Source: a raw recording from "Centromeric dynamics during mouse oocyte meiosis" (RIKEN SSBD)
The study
A collection of confocal time-lapses of mouse oocytes in meiosis, on SUMO, PIAS ligases, Sgo2 and PP2A at centromeres, and on centromeric cohesion.

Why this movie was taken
It is one recording of many. The oocyte expresses mNeonGreen-CENP-C (green) and H2B-mCherry (magenta, chromosomes). Other movies in the set show PIAS1, or its dominant-negative C350S form, fused to CENP-C, and the dominant-negative form without CENP-C; this one carries CENP-C alone, so it probably serves as a comparison for them, though the record does not say so. There is a single fluorescence panel, a maximum projection of 10 planes 2.7 µm apart, so depth is lost and objects at different heights can overlap. Scale 0.068 µm per pixel, field about 30 µm. 42 frames about 20.1 min apart, 0 to 822.4 min; 19 are missing and black, so events can fall in gaps. The stage at the first frame is not recorded and no treatment time is given. Jumps of the whole field are probably re-centring. Images are smoothed, gamma 0.8, with fixed contrast per channel for this movie; bleaching is uncorrected.

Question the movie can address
Where is the CENP-C signal relative to the chromosomes, and how do both change over the recording?

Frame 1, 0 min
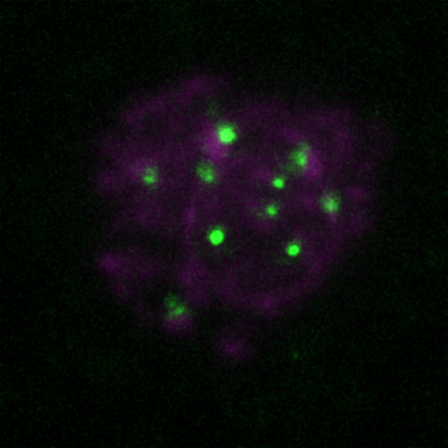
This is a mouse oocyte nucleus, probably still in prophase I arrest with its germinal vesicle intact. H2B-mCherry is spread as dim, uneven chromatin across a rounded territory about 20 µm wide, with no separate condensed chromosomes. A faint chromatin rim about 10 µm across, around a darker interior, probably outlines the nucleolus.

CENP-C is an inner kinetochore protein that links centromeric CENP-A chromatin to the outer kinetochore. A mouse oocyte holds 20 bivalents, and after nuclear envelope breakdown these condense, attach to a spindle and align. At anaphase I, separase removes arm cohesin so that homologues part, while Sgo2-PP2A protects centromeric cohesin and keeps sister chromatids together until meiosis II. The wider study asks how SUMO and PIAS ligases affect that centromeric system; with CENP-C alone, this cell is probably a comparison case, although expressed CENP-C could have effects of its own.

Only about ten CENP-C foci are resolved, far fewer than 40 homologous centromeres, so centromeres are probably clustered, though overlap in projection also lowers the count. Some foci are grainy patches beside denser H2B, as expected of centromeres grouped at chromocentres; others are compact and round. The four or so with little H2B all lie over the nucleolus. In other mouse oocytes chromocentres and centromeric DNA move to the nucleolar periphery (PMC10380668), so these are probably clusters on its surface, although non-chromosomal accumulations of expressed CENP-C cannot be excluded.

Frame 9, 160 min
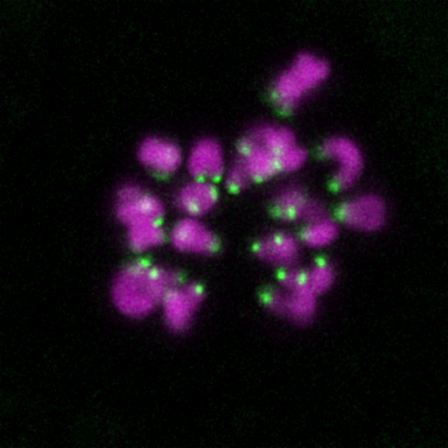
The oocyte has resumed meiosis and is now in prometaphase I: diffuse chromatin has compacted into separate, H2B-bright bivalents. The germinal vesicle chromatin was still dispersed at 20 min, so condensation and presumably envelope breakdown fell in the unrecorded gap before 160 min.

The centromere clusters have come apart into roughly 30–40 smaller CENP-C foci at chromosome ends, as expected for telocentric mouse chromosomes; several bivalents, including a curved one, show two foci, probably one per homologue. Most bivalents ring a chromosome-free centre, with many foci facing inward and arms outward. This resembles the prometaphase belt described in other mouse oocytes, where chromosomes congress along the spindle surface toward the rim of the future equator (PMC12457643), though microtubules are unlabelled here. One bivalent lies apart and may not yet have joined.

By 20 min a compact spot over the nucleolus had become broad and grainy, while a grainy patch elsewhere had become compact, so focus or cluster spread probably sets a focus's appearance. Every CENP-C focus now touches a chromosome, but the gap hides whether the nucleolar spots opened into separate centromeres or partly dispersed.

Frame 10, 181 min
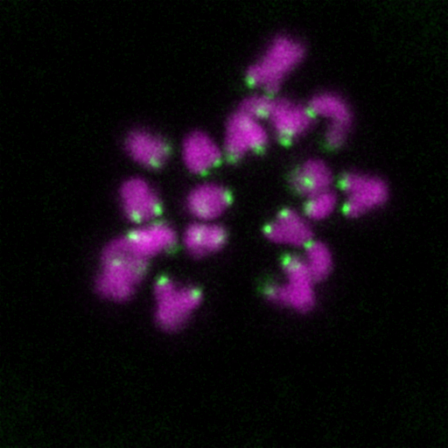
The oocyte is still in prometaphase I, and its bivalents are being rearranged rather than aligned. Most keep the belt-like layout, but the curved bivalent and its neighbours have moved outward by roughly 2–3 µm. That widens the chromosome-free centre and closes the gap to the outlying bivalent, which has not itself moved inward. Spindle growth pushing on the belt, with motors acting on arms and kinetochores, could do this, but without a microtubule marker it remains a guess.

The bivalents now overlap less, so homologous centromeres are easier to pair: the outlying rod, a V-shaped bivalent and one at the belt's edge each carry two CENP-C foci at the end facing the ring. Some of this clarity is probably rotation or focus. Because both foci sit on the same side, these bivalents do not look stretched between opposite poles, so stable biorientation is unlikely yet. CENP-C stays confined to chromosome ends, and no homologues have separated.

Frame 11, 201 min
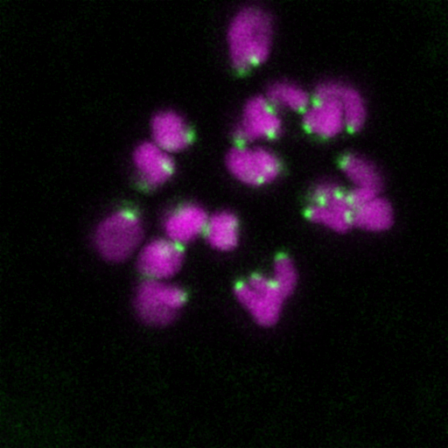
The oocyte remains in prometaphase I. Its bivalents are still changing places and orientation, with no metaphase plate and no homologues parting. The outlying bivalent has not been incorporated: its gap to the belt has reopened to about 2 µm, so the closeness at 181 min was not stable capture, and may have been only overlap in projection. Its distance from the centre of the set has hardly changed, at 10–11 µm, so it and its neighbours have mainly shifted past each other. Its two CENP-C foci still sit together at the end facing the belt, so both homologous kinetochores probably face the same way, without opposing tension.

The left side of the belt has rearranged so much that individual bivalents cannot be followed across 20 min, while several on the right have gathered into an overlapping group. Many centromeres still face the chromosome-free centre. Changing, unstable kinetochore–microtubule attachments, as known from other mouse oocytes, could drive this shuffling, though rotation of the whole assembly may contribute. CENP-C stays in discrete foci at chromosome ends, showing that centromeres keep their identity through the movement.

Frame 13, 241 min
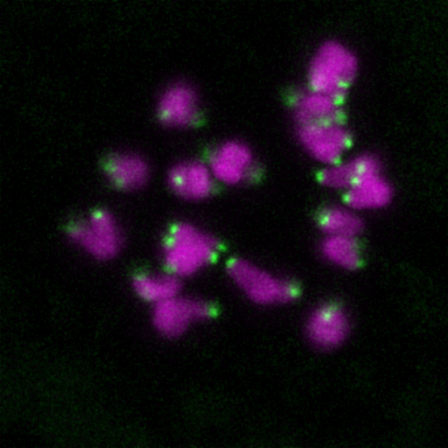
The oocyte is still in prometaphase I, but some bivalents now look pulled from both ends, the first sign in this recording that biorientation may be starting. A tapered bivalent low in the group carries one CENP-C focus at each end, about 4–5 µm apart, and a compact one near the centre has foci on opposite flanks, slightly beyond its H2B. A few others also have foci on opposite sides, along a roughly similar axis. Opposing microtubule pull on homologous kinetochores, with chiasmata holding the homologues together, probably explains this; rotation of bivalents or overlap in projection could mimic it.

Other bivalents lag: some at the left and lower right edges still have both foci on one side. Chromosomes remain scattered, without a plate or visible homologue separation. The topmost bivalent now touches its neighbours, foci facing them; it may be the former outlier, but 40 minutes of rearrangement prevent certain tracking.

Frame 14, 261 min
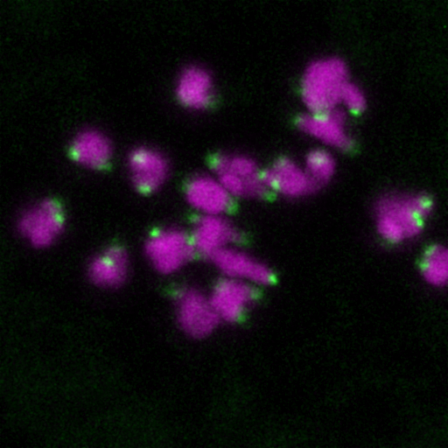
The oocyte is still in prometaphase I, but its bivalents are now sorting into two populations. Near the middle, about five form a loose band, and several have CENP-C foci on opposite flanks about 3–3.5 µm apart, along a nearly shared axis. A slender rod among them carries a clear focus at one tip, with its partner probably hidden in the crowded other end. This strengthens the case for biorientation begun at 241 min: homologous kinetochores are probably pulled toward opposite poles, gathering the bivalents into an early plate.

Others lie scattered to both sides of the band, and the set has spread along that same axis from about 20 to at least 28 µm, reaching the field edge. Spindle elongation carrying uncongressed bivalents poleward could explain this, though rotation may contribute. It is not anaphase: several outliers still carry paired foci on one H2B mass, some on the side facing the band, so they look like unaligned bivalents rather than separated homologues.

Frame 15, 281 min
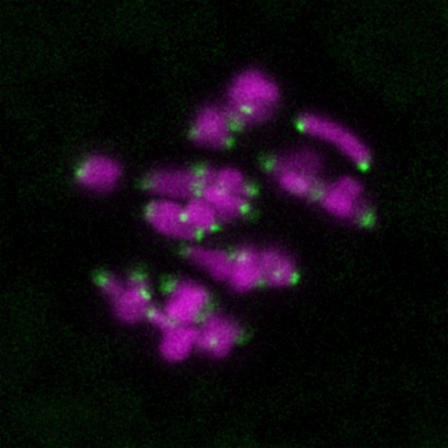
The oocyte is still in prometaphase I, but more of its bivalents now look bioriented. The clearest is a curved rod at the upper right with a sharp CENP-C focus at each tip, about 5 µm apart. Two bivalents below it also appear to have foci on opposite sides, on a similar slanting axis. Homologous kinetochores are probably being pulled toward opposite poles while chiasmata hold the homologues together; the rod's bend suggests that it is not simply pulled straight.

The widely scattered set has drawn back from at least 28 to about 20 µm across, and no chromosomes remain at the field edge. Congression could explain this, though rotation could shorten the projected spread and individual outliers cannot be followed. The widening at 261 min was therefore not lasting elongation of the chromosome array. One bivalent still lies apart on the left, and the rest form clumps separated by gaps, so the loose band has not tightened into a plate. No homologue separation is evident.

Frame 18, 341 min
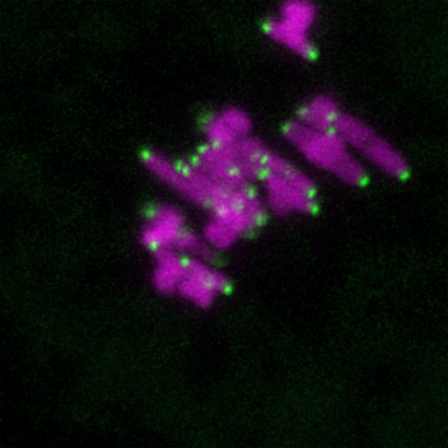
The oocyte has probably reached late prometaphase I, because most resolvable bivalents are now stretched along one shared slanting axis. Two rods on the right carry a CENP-C focus at each end, about 6 µm apart, against about 5 µm for the clearest rod at 281 min. CENP-C foci also line opposite flanks of the crowded middle group. H2B runs unbroken between the paired foci, so this fits homologous kinetochores pulled toward opposite poles while chiasmata resist, and not anaphase.

The bivalents stand side by side in a loose band roughly across that axis, the first plate-like order here. A better side-on view may add to the effect, and two missing frames hide how it formed. The plate is incomplete: one bivalent lies beyond a gap, although its foci, about 3.5 µm apart, share the axis, so it appears bioriented but still separate from its neighbours. At the lower left, some attachments remain unclear.

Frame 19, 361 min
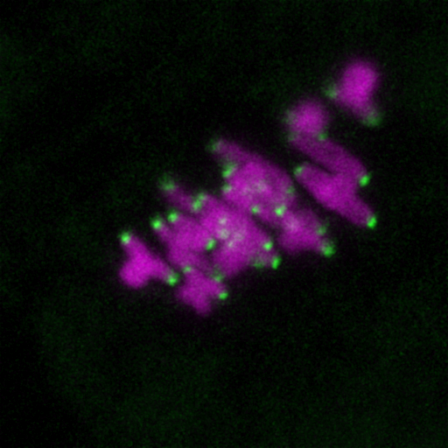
The oocyte is approaching metaphase I: nearly all resolvable bivalents now stand side by side in one loose band, about 22 µm long, lying roughly across the axis shared by their paired CENP-C foci. The lower left has changed most. At 341 min its attachments were unclear, but its end bivalent now has a focus at each of two opposite tips, about 4 µm apart, with H2B bulging outward between them. This fits opposing pull on homologous kinetochores, with chromosome arms pushed aside, though rotation may also have exposed the pair.

The separate bivalent's gap to its neighbours has narrowed from roughly 2.5 to 1 µm, with its foci still on the shared axis. It has come more into line with the band but remains about 11 µm from the centre of the others, and a compact neighbour has moved out toward it, so it is bioriented without clearly being drawn in. The clearest rod on the right keeps its foci about 6 µm apart with continuous H2B, so stretch has been sustained without homologue separation. Its upper neighbour now bends. Foci remain staggered across the band, so alignment is incomplete.

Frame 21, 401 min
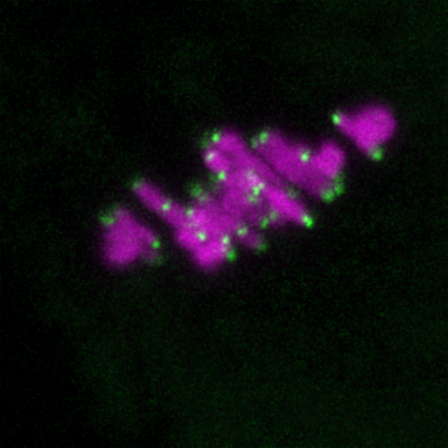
The oocyte remains close to metaphase I, with its bivalents apparently held by opposing pulls in a plate that has not shortened. The band is still about 21–22 µm long. It now lies more obliquely to the shared axis of the CENP-C pairs: the band has tilted by about 13° while the pair axis has kept its direction, so the bivalents have probably slid past one another along the spindle rather than turned as a set.

The separate bivalent on the right keeps its roughly 1 µm gap, though it now lies in line with the band, and the one at the opposite end also stands clear of its neighbour. Both keep CENP-C foci on opposite sides, about 3.5–4 µm apart, with H2B bulging outward. They look bioriented, with arms pushed to the plate's rim.

Inner bivalents form long rods, the longest about 8 µm unless two overlap. One tip carries two touching foci, perhaps sister centromeres, near the resolution limit. H2B stays continuous along the rods, so there is no sign of anaphase.

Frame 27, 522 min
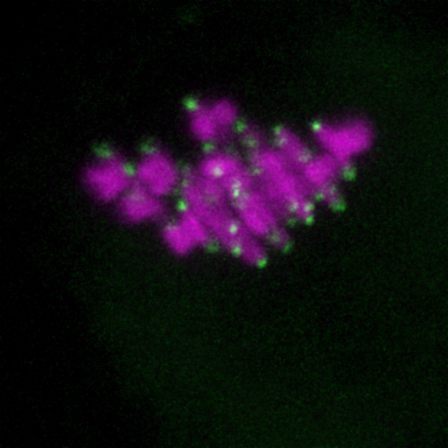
The oocyte stays in late prometaphase or early metaphase I while its chromosomes approach the cell surface. From 421 min the outer margin of the cytoplasm is visible about 14 µm from the nearest chromatin, and by 522 min it is about 9 µm away. This probably reflects migration of the spindle toward the cortex, which in other mouse oocytes occurs about 4–7 h after envelope breakdown (PMC6168559), although rotation in depth may contribute.

Opposing pulls persist: the rods still share one slanting axis, with CENP-C foci lining the band's two pole-facing flanks and H2B continuous along the rods, so chiasmata and arm cohesin probably still resist. The plate hardly tightens, at about 20 µm long, and keeps rearranging. The end bivalent on the right retains its foci nearly 4 µm apart; its gap closes by 441 min, parts again slightly and is closed at 522 min, so this contact need not be stable joining. At the left end, several compact masses have fanned out, and another protrudes from one pole-facing flank, making the band broader than at 401 min. Such misplaced bivalents might help delay anaphase, though checkpoint activity is not visible here.

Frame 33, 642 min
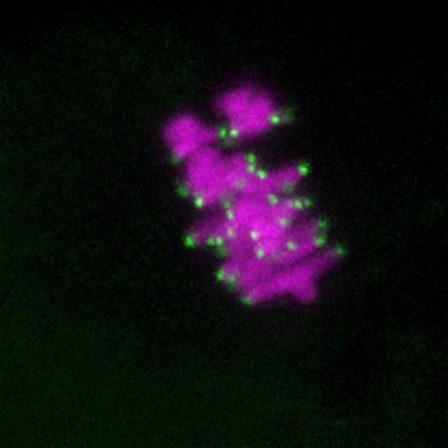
The oocyte has reached a more compact metaphase I plate, and most of its bivalents look bioriented. The band shortened from about 20 to 16–17 µm by 562 min. By 582 min it lay squarely across the rods, with CENP-C foci lining both pole-facing flanks, so the fanned-out and protruding bivalents had probably been drawn in.

The plate now lies about 6 µm from the oocyte margin, closer than the 9 µm at 522 min, so approach to the cortex has continued. Plate and rods have turned together by roughly 60° since 582 min, and the margin has swung round in the same sense, so the whole oocyte has probably rotated rather than the spindle alone.

Congression is not stable at one end. A bivalent there now stands about 1 µm clear and is displaced toward one pole, though its two foci remain about 3 µm apart on the shared axis. At the opposite end, a rod about 7 µm long has continuous H2B and a side-projecting arm, as expected where chiasmata still hold homologues. Some closely paired foci may be sister centromeres or overlapping neighbours. Homologues have not visibly separated.

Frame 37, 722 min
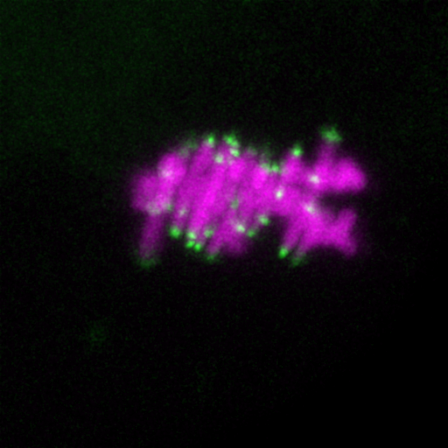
The oocyte is still in metaphase I, and its plate has become more orderly: most bivalents now run side by side as nearly parallel rods, with CENP-C foci lining both pole-facing flanks about 6.5–7.5 µm apart. Sustained opposing pull on homologous kinetochores probably aligned them. The plate lies only about 4.5 µm from the oocyte margin in projection, as expected of a spindle near the cortex before polar body formation. Plate, rods and margin have all turned together by about 120° in the same sense as before, so the whole oocyte has probably kept rotating.

The ends remain less regular. Following that turn, the end where a bivalent stood clear is now on the right, where a cleft separates two H2B-bright masses, each with foci about 3–3.5 µm apart. They are therefore probably the same two end bivalents, still offset toward opposite poles, with congression there unfinished 80 min later. At the left, a slender rod reaches poleward with a faint CENP-C focus at its tip. H2B remains continuous across the central plate, so general homologue separation has not begun.

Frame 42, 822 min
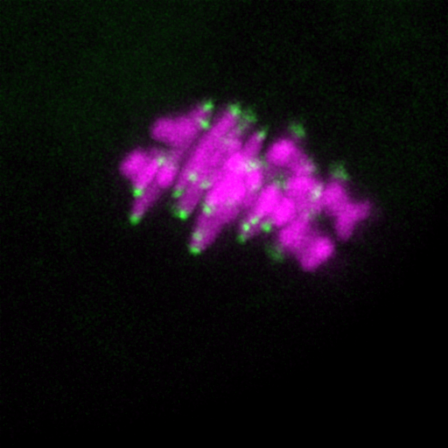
The oocyte is still in metaphase I when the recording ends: chiasmata and arm cohesin probably still resist the pull on homologous kinetochores. Several rods remain 7–8 µm long with continuous H2B and a CENP-C focus near each end, and no separated homologue sets are visible. The total H2B signal never falls by half, as it did in a companion oocyte that divided, so anaphase was not missed in a gap.

The order seen at 722 min has not lasted. Plate and rods tilted by about 20° by 762 min with the lower-left flank still regular; an hour later, gaps part the rods and CENP-C foci are staggered along both flanks. Bivalents have probably slid along the spindle, though rotation may expose gaps. At both ends, H2B bulges outward, consistent with arms pushed to the rim.

The plate stays 4–5 µm from the oocyte margin, so the spindle seems in place, yet at least 11 h have passed since condensation. Other mouse oocytes divide about 7–9 h after envelope breakdown (PMC6168559). Of three companion CENP-C oocytes, one divided within about 8.5 h and two still held bivalents after more than 12 h, so the delay is not peculiar to this cell. Checkpoint activity, imaging stress, CENP-C expression or culture could contribute.

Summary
The mouse oocyte turns dispersed prophase chromatin into 20 bivalents, whose homologous centromeres must attach to opposite spindle poles while chiasmata, secured by arm cohesin, hold them together. At 0 min chromatin was diffuse and CENP-C lay in about ten foci, probably mostly clustered centromeres. By 160 min bivalents had condensed into a prometaphase belt, with roughly 30–40 CENP-C foci, many facing the chromosome-free centre. They shuffled at 181–201 min, some with both homologous foci on one side.

From 241 min foci appeared at opposite bivalent ends, suggesting biorientation. By 341–361 min most resolvable bivalents shared one axis in a loose band. The plate remained irregular until 522 min and shortened to 16–17 µm by 562 min. Meanwhile the chromosomes neared the oocyte margin, from about 14 µm at 421 min to 4–5 µm from 722 min, probably by spindle migration to the cortex. Plate and margin turned together by about 60° and then 120° between 582 and 722 min, so the oocyte itself probably rotated. At 822 min the plate was looser again, with rods 7–8 µm long and continuous H2B. Anaphase was not seen and total H2B never halved, so cohesion between homologues probably held throughout. Spindle, cohesin and checkpoint were unlabelled, so their roles are inferred.

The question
The movie answers this partly. After condensation, CENP-C sits in discrete foci at chromosome ends, as expected for telocentric chromosomes. At 0 min its foci lie beside denser H2B or, where H2B is thin, over the nucleolus. At 201 min many face the belt's centre, paired on one side of several bivalents. At 341 min they occupy opposite tips of stretched bivalents, and at 522 and 822 min they line the plate's pole-facing flanks. Thus centromeres go from clustered to dispersed to apparently bioriented. Condensation fell in missing frames, projection hides many pairs, and the oocyte did not reach anaphase. One oocyte cannot show what PIAS1 or its dominant-negative form changes.

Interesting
1. The oocyte stays condensed for at least 11 h, and its plate comes within 4–5 µm of the margin, yet it does not divide. Two of three companion CENP-C oocytes also kept their bivalents for more than 12 h; the third divided within about 8.5 h, near the usual 7–9 h (PMC6168559). Misplaced bivalents may sustain the checkpoint, or imaging, CENP-C expression or culture may delay it. I am confident of the duration, not the cause. Uninjected and unimaged controls, a cyclin B1 or securin reporter, MAD2 staining and MPS1 inhibition would separate these.

2. Bivalents at the plate's rim often keep foci only 3–4 µm apart with bulging arms, while inner rods reach 7–8 µm. In other mouse oocytes inner chromosomes stretch first, but by metaphase control oocytes show no such bias, whereas outer bivalents stay unstretched when KIF11 is halved (PMC12457643). Weak outer pulling, chiasma position or viewing angle could explain it here. Confidence is moderate for the pattern and low for the cause. Three-dimensional kinetochore tracking, chiasma mapping in spreads and cold-stable microtubule staining would test it.

3. Some bright, compact CENP-C spots at 0 min have little H2B beneath them, all over the nucleolus, and no focus lies off the chromosomes at 160 min. They are probably centromere clusters on the nucleolar surface, but some could be non-chromosomal accumulations that disperse. A companion CENP-C oocyte filmed through condensation had two spots off the chromatin in one frame and none 15 min later. Confidence is moderate that they are centromeric. CENP-A staining, lower expression, FRAP and faster imaging through envelope breakdown would distinguish them.

